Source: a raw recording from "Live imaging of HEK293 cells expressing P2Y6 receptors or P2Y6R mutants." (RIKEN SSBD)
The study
The authors study what controls internalization of P2Y6, a Gq-coupled receptor. In this series, HEK293 cells express P2Y6 mutants with one cysteine changed to serine, one field per mutant, and are treated with UDP; the series is inferred to test each mutant's signalling.

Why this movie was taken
It is the recording for the C46S mutant. The single fluorescence channel is inferred to be a cytosolic calcium dye, brighter with more calcium (probably Fura-2 at 340 nm, not a ratio), not a receptor label. Which cells carry the receptor is unknown. Left: fluorescence in grey. Right: smoothed, background-subtracted dF/F against frames 8-17; dark grey no change, red +25%, orange +50%, yellow +75%, white +100% or more, blue -35%, light blue -70%; dim areas black. There are 49 frames, 10 s apart, 0 to 8 min. UDP addition at about 3 min (frames 18-19) is inferred; dose is unknown. There is no bleaching or motion correction: dye fading reads blue, and movement makes paired red and blue edges. Scale unknown; no wild-type or empty-vector recording is available.

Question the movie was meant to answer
Does fluorescence in cells expressing C46S P2Y6 change after UDP, and if so when, in which cells and for how long?

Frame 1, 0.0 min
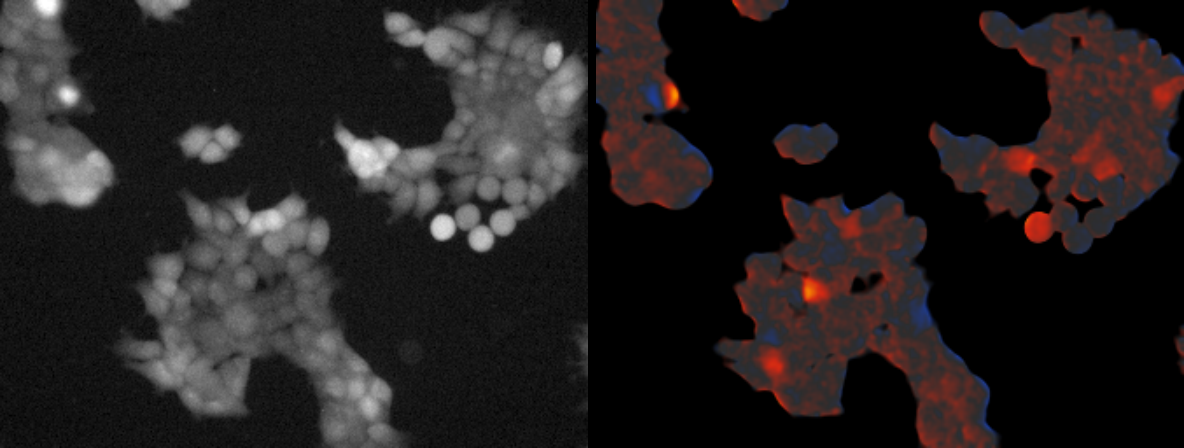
These HEK293 cells, clustered in adherent islands, should carry P2Y6 with cysteine 46 changed to serine, though which cells express it is unknown. In other work, UDP binding to P2Y6 activates Gq and phospholipase Cβ. The IP3 this produces opens ER calcium channels, so cytosolic calcium jumps within seconds; SERCA and plasma membrane pumps then clear it, while store-operated entry can prolong the signal. Cysteine 46 probably lies in the first transmembrane helix, so the experiment asks whether losing its thiol leaves the receptor able to reach the surface, bind UDP and couple to Gq.

UDP is not yet present, and the cells are at rest: the presumed calcium dye fills whole cells, and most sit near or slightly above their coming baseline. That small, widespread excess probably reflects dye fading rather than higher calcium. A few single cells stand out, including a rounded one at the margin of the upper right island and one inside the central island. They may be having spontaneous calcium rises, though one frame cannot show this. Paired gain and loss around the brightest cell at the left suggests movement. Rounded cells are also brighter partly because they are thicker, so raw brightness does not rank their calcium.

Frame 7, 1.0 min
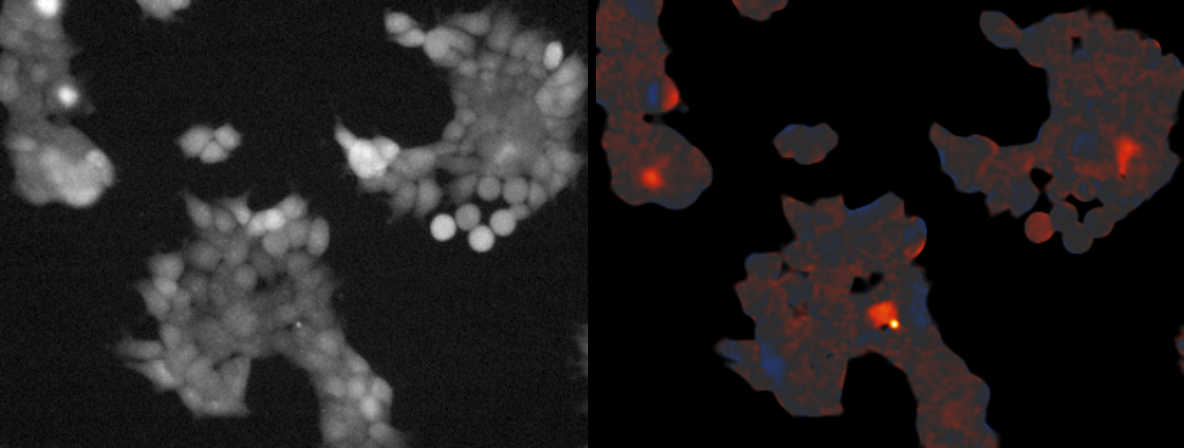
The cells are signalling spontaneously before UDP, one or a few at a time. In the central island, the cell raised at the start returns toward baseline within about 30 s. A cell near its lower left margin alternates between excess and deficit, which looks like repeated calcium spiking, too fast for 10 s sampling to time properly. Its "deficit" probably means only that its baseline includes spikes. Near the island's notch, one cell peaks at 0.7 min and drops by 0.8 min as an adjacent cell rises; gap junctions or released nucleotide could link them, but so could coincidence. The tiny intense spot beside them shifts between frames, so it is probably a drifting particle.

Brief rises also occur in both other large islands. Low-level IP3 signalling is plausible, and the receptor itself is a candidate source: in other work, HeLa cells given P2Y6 oscillated without any ligand on soft silicone, though not on glass [PMC11817550]. Nothing here yet shows whether C46S does this. The rounded marginal cell declines only slowly, so my suggestion of a spontaneous rise there weakens. The general excess subsides too, consistent with dye fading.

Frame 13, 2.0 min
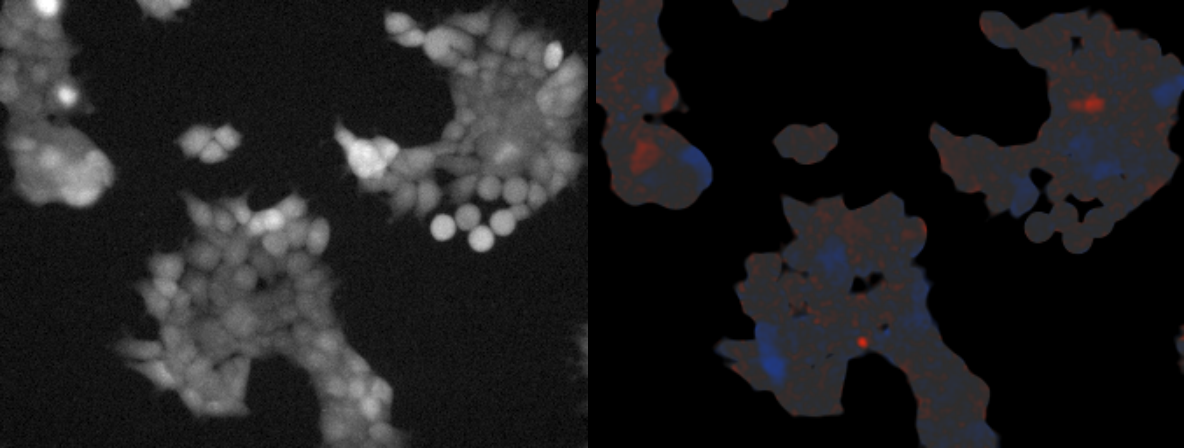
The cells keep firing brief, unsynchronised calcium rises without UDP, and neighbours often fire in sequence. In the central island, two cells near the left margin rise at 1.2 min; by 1.3 min one has fallen while the other stays up and the cell below joins. A pair on the opposite margin peaks around 1.5 min and is down 10 s later. The repeated spiker at the lower left rises at 1.3 and again at 1.7 min with a trough between, supporting genuine oscillation.

In the upper right island, activity passes through adjacent cells along a curved path from 1.0 to 1.7 min. That strengthens the case for cell-to-cell spread, probably by gap junctions or released nucleotide acting on native P2Y receptors, though neither is tested.

By 1.8 to 2.0 min firing is sparse. Recent spikers now read below baseline largely because that baseline averages in their spikes, so this need not mean calcium fell below rest. C46S remains untested, and any UDP response must exceed this activity in size, duration or synchrony.

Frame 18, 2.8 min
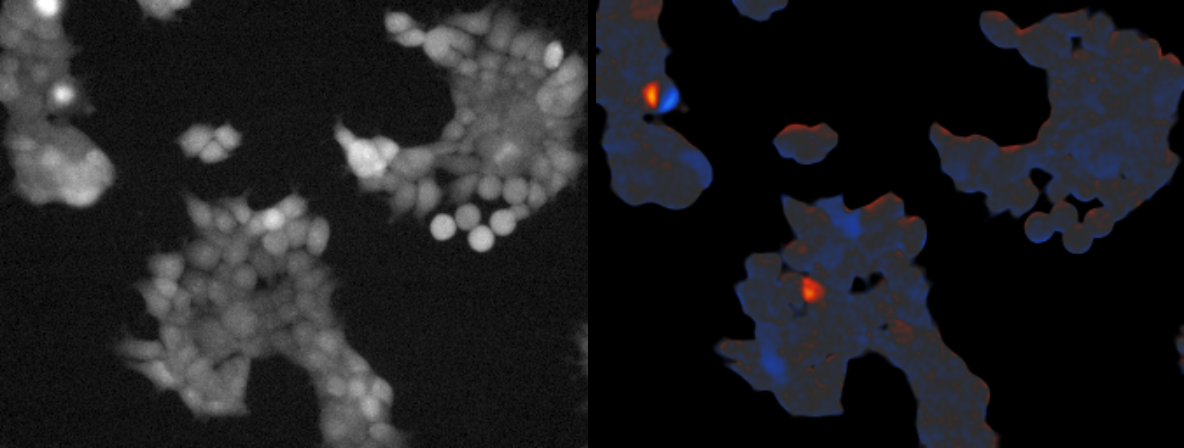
The cells keep firing isolated calcium spikes, and nothing yet looks like a response to UDP. In the central island, the repeated spiker near the lower left margin fires again at 2.2 min and is below baseline 10 s later. Its six spikes so far, at 0.0, 0.5, 0.8, 1.3, 1.7 and 2.2 min, come every 20-30 s, so it looks like a calcium oscillator with a period near 26 s, probably cycles of IP3-driven ER release and reuptake; near 2.6 min, when the next is due, it shows only a partial rise. A cell at the outer edge of the upper right island is a second oscillator, firing at 0.0, 0.5, 1.2, 1.7 and 2.3 min, about every 35 s. Different periods suggest that each cell sets its own rhythm.

A marginal cell of the left island's lower lobe rises at 2.5 min, as it did at 0.8 and 1.5, and has recovered by 2.7. At 2.8 min a single interior cell of the central island rises by about 30-45%, while its neighbours stay flat.

The brightest left cell shifts abruptly by 2.5 min; its lasting gain and loss is displacement. Thin gains along upper island edges at 2.8 min suggest the whole field moved slightly. The mild general deficit fits dye fading.

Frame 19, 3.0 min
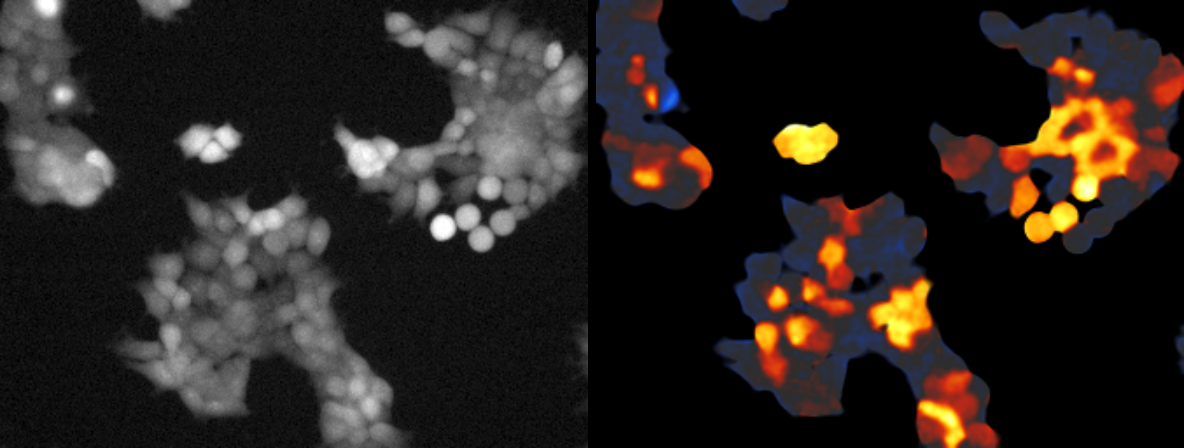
Cells across all the islands raise calcium together within a single 10 s interval, which fits UDP reaching them and C46S receptors coupling through Gq to IP3-driven ER release. The spikes before this never involved more than about 4% of the cell area at once; now about a third of it rises, weak cells by 20-40% and strong ones by 50-90%. The isolated four-cell cluster, with no contact to other cells, rises as a whole by about 70%, so a signal arriving through the medium explains the synchrony better than gap-junction spread.

The response is patchy: a large block of the upper right island and three of its five rounded marginal cells rise, while the other two and many neighbours stay flat. It is not random, though. The cells that spiked before UDP are almost all among the responders: about 92% of their area rises, against 29% elsewhere. Receptor expression may be what both share, since P2Y6 can drive oscillation without ligand in other work [PMC11817550]; larger stores or readier IP3 signalling would fit too. Native P2Y receptors, or ATP released by the disturbance of addition, could also contribute, and without a vector control neither is excluded. The slight field shift at 2.8 min is at least partly undone, perhaps reflecting handling of the dish.

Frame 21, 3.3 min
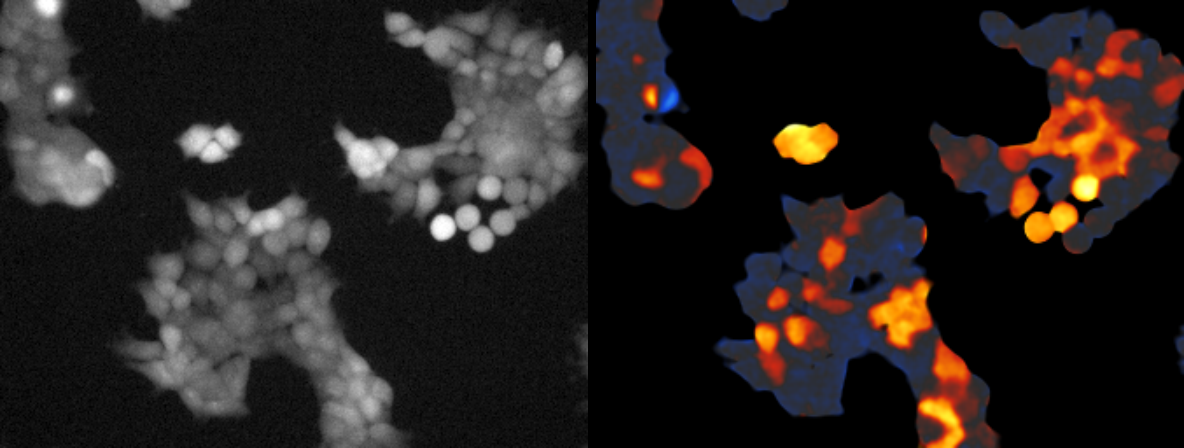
The strongest responders hold their calcium up instead of spiking. Over 20 s the isolated cluster slips from about +72% to +62% and the rounded cell touching the upper right island stays near +90%, whereas most earlier spontaneous spikes were gone within 10-20 s. Continuing IP3 production and store-operated entry probably sustain this; in other work P2Y6 desensitizes slowly. The recording saturates in the brightest, outermost rounded cell, so its flat top may hide a higher peak.

Other cells already give ground. The block on the central island's right flank falls from about +64% to +49%, the upper right block from +61% to +47%, and the left island's lower lobe loses much of its faint rise. The interior cell that fired at 2.8 min reaches about +50% at 3.0 and is below +30% by 3.3, a brief response. The two regular oscillators rose with the rest and now decline smoothly, without a new spike.

The two flat rounded cells stay flat beside strong responders, weakening the latency explanation and favouring uneven receptor expression. A few cells do join late: some along the upper part of the upper right island, and others in the central island's lower right arm. One near the upper right island's outer edge peaks at 3.2 min and is falling by 3.3. Low receptor number or relay from neighbours could explain these delays.

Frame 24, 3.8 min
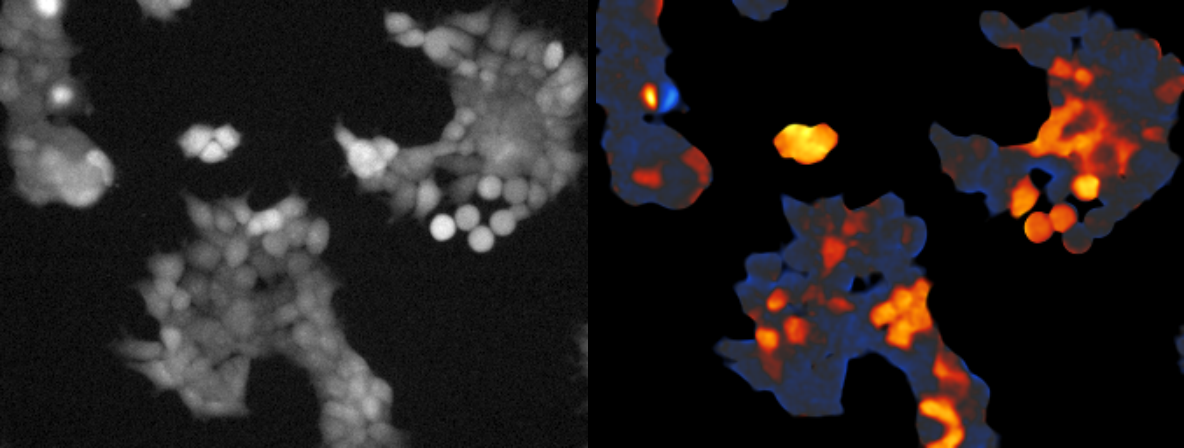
The cells are separating into sustained and transient responders. The isolated cluster barely declines, and the central island's right flank keeps a core near +50%, so these cells probably still make IP3 and admit calcium through store-operated channels. Most late joiners along the upper part of the upper right island are back near baseline by 3.7 min, which fits a brief ER release without much continuing drive.

Recovery also differs between cells bathed in the same medium: of the three responding rounded cells, the outer two ease to just under +40%, while the one touching the island, which began higher, has come down to about +65%. Their two flat neighbours hardly change, so dye fading cannot explain that decline; receptor number or pump activity might set its pace.

Some responders pulse on top of their raised calcium. The notch-facing side of the island's large block dips at 3.3 min and strengthens at 3.5, the late joiner near the outer edge fires again at 3.5, and a patch in the central island's arm dips at 3.5 and recovers by 3.8 min. Repeated ER release and refilling would do this. C46S thus appears compatible with prolonged signalling, although native receptors remain unexcluded.

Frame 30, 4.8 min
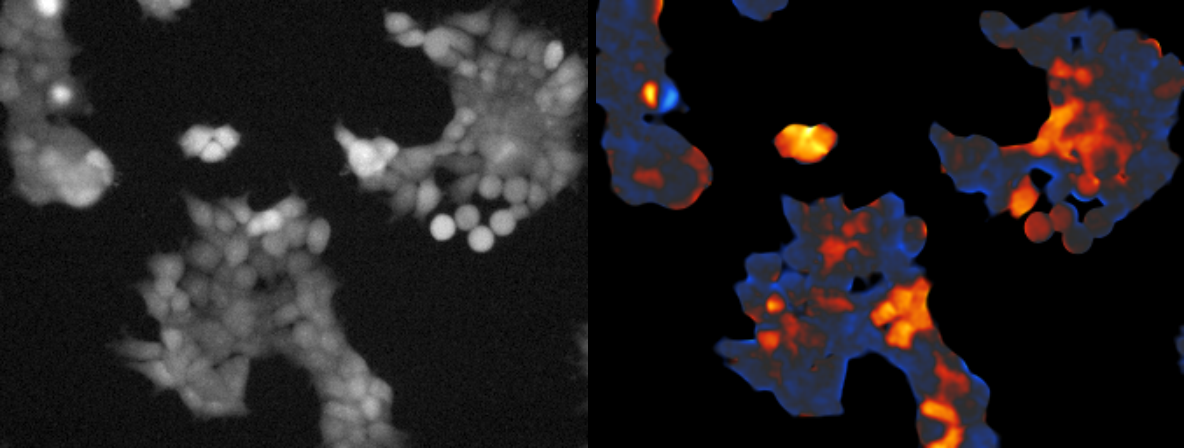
The three rounded responders recover on similar schedules, while several attached groups keep their calcium high. The outer two fall from just under +40% to about +17% and +10%. The one touching the island falls from about +65% through +60% at 4.0 min to near +20% by 4.8. It peaked higher, but all three lose half their rise between about 3.8 and 4.3 min, so they differ more in size than in timing. Falling IP3 or weaker calcium entry, with pumps catching up, could produce this; receptor desensitization or internalization is possible, but this dye cannot show it.

The neighbouring elongated cell eases only to about +40%, and the isolated cluster and the central island's right flank also persist. UDP is therefore probably still present, but cells with many receptors could keep responding as its level falls, so breakdown by ecto-nucleotidases is not excluded.

The large block's notch-facing side pulses at 4.0, 4.3 and 4.8 min, swinging between about +25% and +55%. With the pulse at 3.5 min this is an oscillation every 20-30 s on a raised plateau, close to the spiking rhythms before UDP. Patches on the central island's left side keep fading.

A cell beside the brightest left cell, which had hardly responded at 3.0 min, rises faintly at 4.2, peaks at 4.3 and is nearly back by 4.5 min, resembling the spikes seen before UDP.

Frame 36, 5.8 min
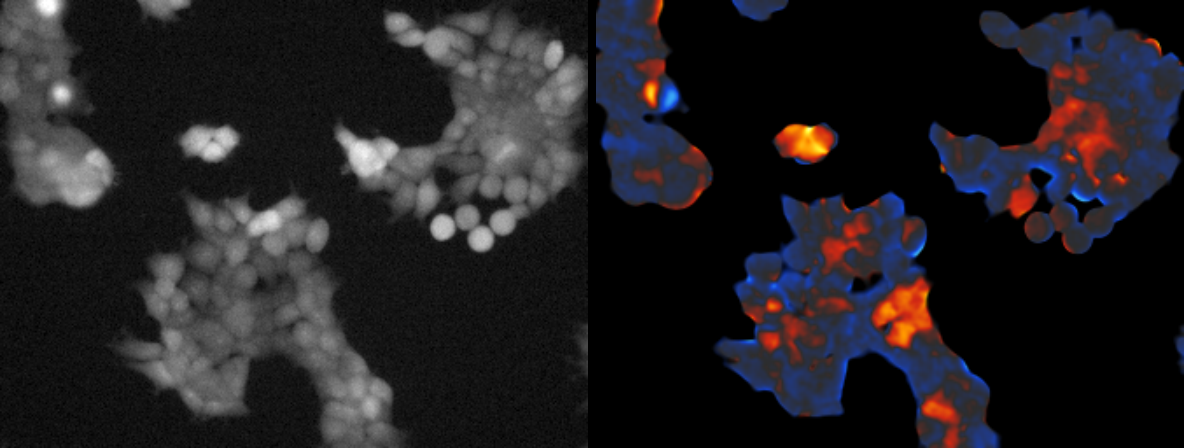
The responses that were already weakening now decline steadily, while the strongest groups still hold their calcium up almost three minutes after the synchronous rise. The three rounded responders drift to within about 6% of baseline, and the elongated cell beside them eases from about +40% toward +25%. In the upper right block, the notch-facing side sinks without another clear pulse, so its oscillation has stopped as its plateau runs down. Falling IP3 would do both: too little is left to trigger repeated ER release, and with shrinking store-operated entry the pumps win gradually.

The core of the central island's right flank stays near +50%, and the isolated cluster loses calcium slowly, its average falling from about +50% to near +40%. Dye fading cannot explain such selective recovery, and a fall in UDP could do so only if cells differ in sensitivity to it. The cluster's edges now show paired gain and loss, so slight movement may shape its apparent hot spot. In the central island's arm, the upper patch fades by about 5.5 min while the lower one persists, weakened. A cell above the brightest left cell rises faintly by 5.8 min, perhaps another spontaneous spike.

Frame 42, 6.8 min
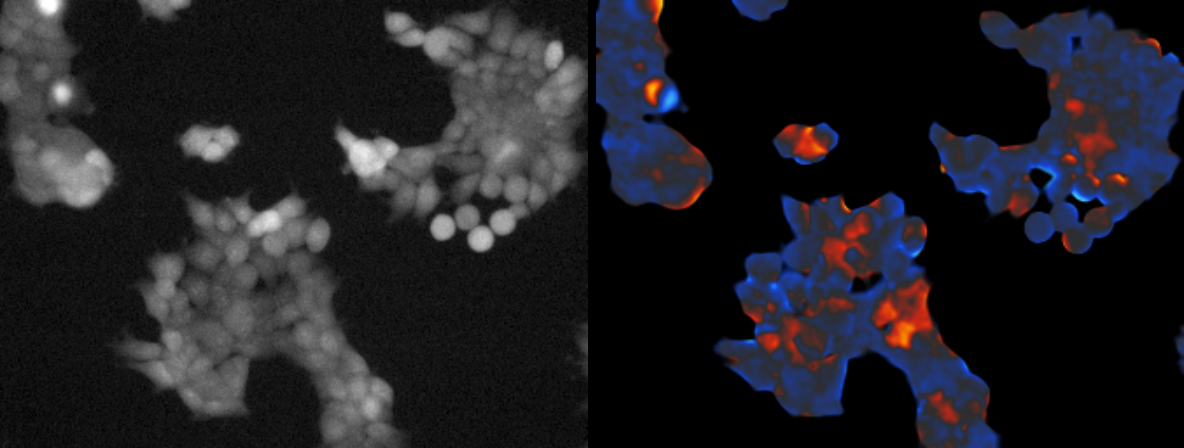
Even the most persistent responders are now giving up their calcium plateau, so pumping probably exceeds release and entry almost everywhere. The isolated cluster drops fastest: its core, still near +45% at 6.3 min, is near +26% by 6.8, and its average is close to +10%. The central island's right flank slips more slowly, keeping a core near +45%. The elongated cell falls to about +10% or less, and the large upper right block shrinks to weak patches.

All three rounded responders slide below baseline after about 6 min and settle 7-10% under it. Their two unresponsive rounded neighbours stay within 2% of baseline, so dye fading does not explain this. Pumps still working hard after the response could pull calcium under its earlier level; dye loss or a small change in cell volume would look the same. Flat attached cells also read about 6% low, so fading or thinning probably matters there.

The cell above the brightest left cell stays raised through 6.2 min and is back by 6.3, supporting a brief spike like those before UDP. This cell did not rise with the others at 3.0 min, so its firing does not depend on a UDP response. A weak rise in the upper central island persists.

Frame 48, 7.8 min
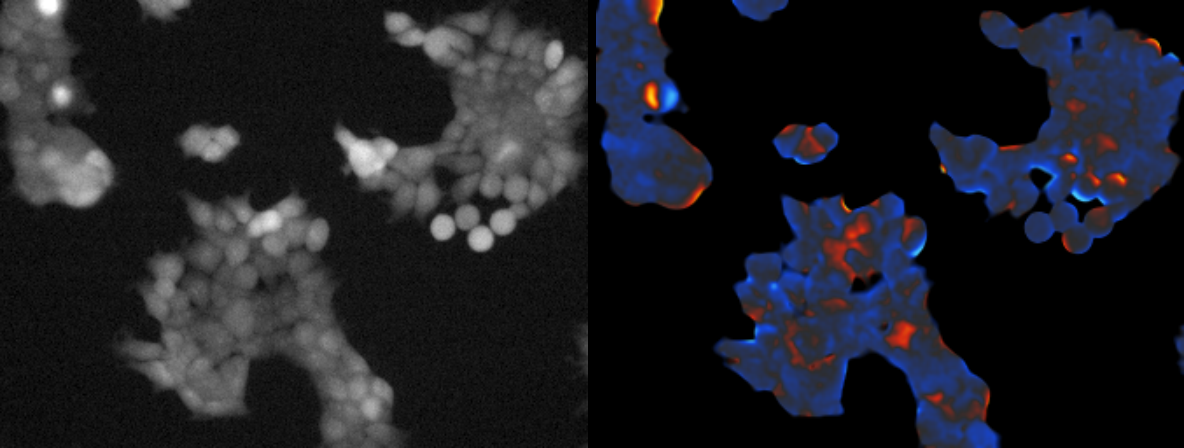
The last sustained responders are letting calcium fall cell by cell, nearly five minutes after the synchronous rise. On the central island's right flank, the upper cells lose most of their gain by about 7.3 min. One neighbour stays near +40% until then and eases to about +28%. That staggered ending within one group suggests that each cell's balance of IP3, calcium entry and pumping sets its plateau, with little equalisation through gap junctions. The isolated cluster is back at baseline on average by about 7.3 min; the weak gain left in its core beside dark edges is largely movement. The upper right block is almost gone.

The upper central patch, a responder at 3.0 min, now barely changes while others decline, so slow shape or focus change may contribute to it. The rounded cell at that island's margin shows paired gain and loss, so it is probably moving.

The two oscillators that fired every 26-35 s before UDP have not spiked again since the synchronous rise, long after their calcium returned near baseline. Partly depleted stores, IP3-receptor inhibition or receptor desensitization could silence them.

C46S cells thus probably retain Gq signalling, with patchy responses lasting from under one to at least nearly five minutes. Without vector and wild-type controls, native receptors and normal potency remain untested, as does internalization.

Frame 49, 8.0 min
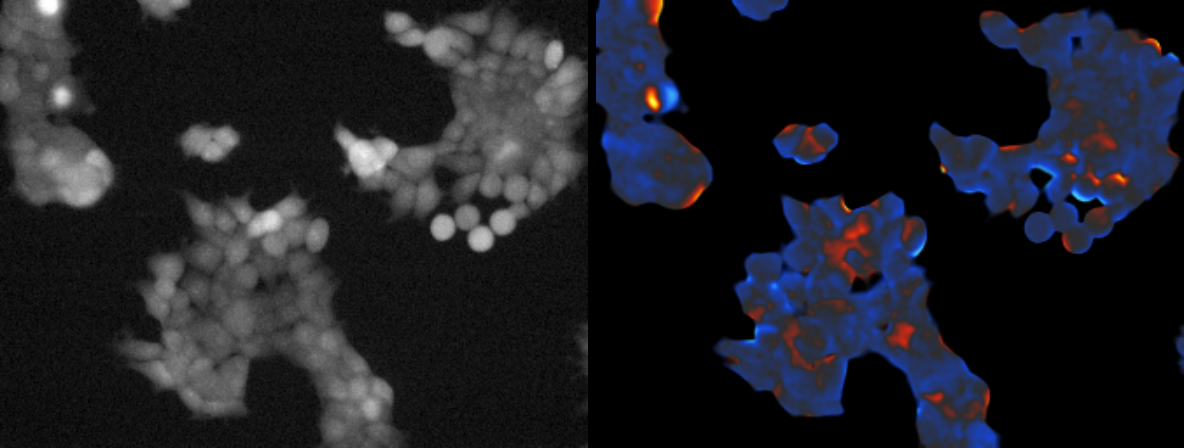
The last clearly sustained cell, on the central island's right flank, is still losing calcium slowly when the recording ends. It eases from about +28% to +22%, with no abrupt switch-off, as expected if IP3-driven release and calcium entry are fading while the pumps keep working. It has not reached baseline five minutes after the synchronous rise, so the length of its response is a minimum, not a measured duration.

Elsewhere the cells barely change. The isolated cluster averages at baseline, with only a weak gain in its core, and the upper central patch keeps its weak gain. The curved band at the central island's lower left follows cell borders, so slow shape change is as likely as calcium. No new spike appears, but this interval alone is too short to show that spontaneous firing has stopped.

The movie therefore supports a UDP-timed, patchy and often prolonged calcium response in C46S cells; whether the mutant alone produces it, or is internalized normally, remains open.

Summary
HEK293 cells, presumed to carry C46S P2Y6, keep cytosolic calcium low with pumps. In other work, UDP-bound P2Y6 acts through Gq and phospholipase Cβ to make IP3, which releases ER calcium; store-operated entry can prolong the rise. From 0 to 2.8 min the cells fired brief, unsynchronised calcium rises, singly or in small groups, mostly over within 10-20 s; two cells oscillated with periods near 26 and 35 s. By 3.0 min, about a third of the cell area across separate islands rose together, weak cells by 20-40% and strong ones by 50-90%, while many neighbours stayed flat. Nearly all the cells that had spiked before were among the responders.

Weak responders and late joiners began recovering by 3.3-3.7 min. Rounded cells beside the upper right island lost half their rise by about 3.8-4.3 min and were near baseline by 5.8. Some cells pulsed on their plateau until 4.8 min. The isolated cluster held on until about 6.3 min and was back at baseline by 7.3; the central island's right flank declined cell by cell. At 8.0 min one flank cell still kept about +22%. Falling IP3 and calcium entry, with pumps continuing, probably explain the recovery. Dye fading and movement make small late changes unreliable.

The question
The movie answers this partly. Fluorescence clearly increases by 3.0 min, at the inferred UDP addition; 2.8 min, before the rise, and 3.8 min, during it, show the contrast. Responders include the isolated cluster, much of the upper right block, three of five rounded cells, the elongated cell beside them, and the central island's right flank and arm, with weaker patches elsewhere. Responses last from under one minute to about five; the frames at 5.8 and 8.0 min show the staggered decline, and the last cell is cut off by the recording's end. Recordings of four other cysteine mutants (C52S, C119S, C148S, C220S) also rise in patches by 3.0 min, and in some the field is jolted just before, which supports the addition time. C46S therefore probably still signals. But because every mutant responds and there is no vector, wild type or receptor label, native receptors, addition artefacts, altered potency and internalization remain unresolved.

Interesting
1. Spontaneous firing and UDP responsiveness go together. About 92% of the area that spiked before UDP responds at 3.0 min, against 29% elsewhere, and the interior cell that fires at 2.8 min also responds, briefly. P2Y6 expression could drive both: in HeLa cells it causes ligand-independent oscillation on soft silicone, but not on glass [PMC11817550]. This field also fired far more than the four sister fields (about 30 detected rises against 0-8), though with one field each that may be chance. Two left-island cells spike later, at 4.3 and 5.8-6.2 min, with little or no UDP response, so some firing is separate. I am confident in the overlap, with low confidence in its cause. Test with tagged receptor, vector controls, a G-protein-uncoupled mutant and apyrase.

2. UDP silences the two regular oscillators for the remaining five minutes, even after their calcium returns to baseline. Store depletion, IP3-receptor inhibition or receptor desensitization could do this. Confidence in the silence is high for these two cells. Test by measuring ER calcium, washing UDP out and watching for spikes to return.

3. Plateau duration varies between touching cells: flank cells let go separately, and the elongated cell outlasts the rounded cells beside it. Receptor number, calcium entry or pumping could set each plateau. I am confident in the variation, not its cause. Test by correlating duration with surface receptor, removing external calcium or blocking Orai, and perfusing UDP continuously to exclude its breakdown.

4. Pre-UDP rises sometimes pass between neighbours, notably along the upper right island at 1.0-1.7 min. Gap junctions or released nucleotide could relay them, but chance remains possible. Confidence is low to moderate. Test with faster imaging, shuffled-position statistics, apyrase and connexin knockout; carbenoxolone is a poor choice because it also inhibits IP3-evoked calcium signals in endothelium [PMC9328419].

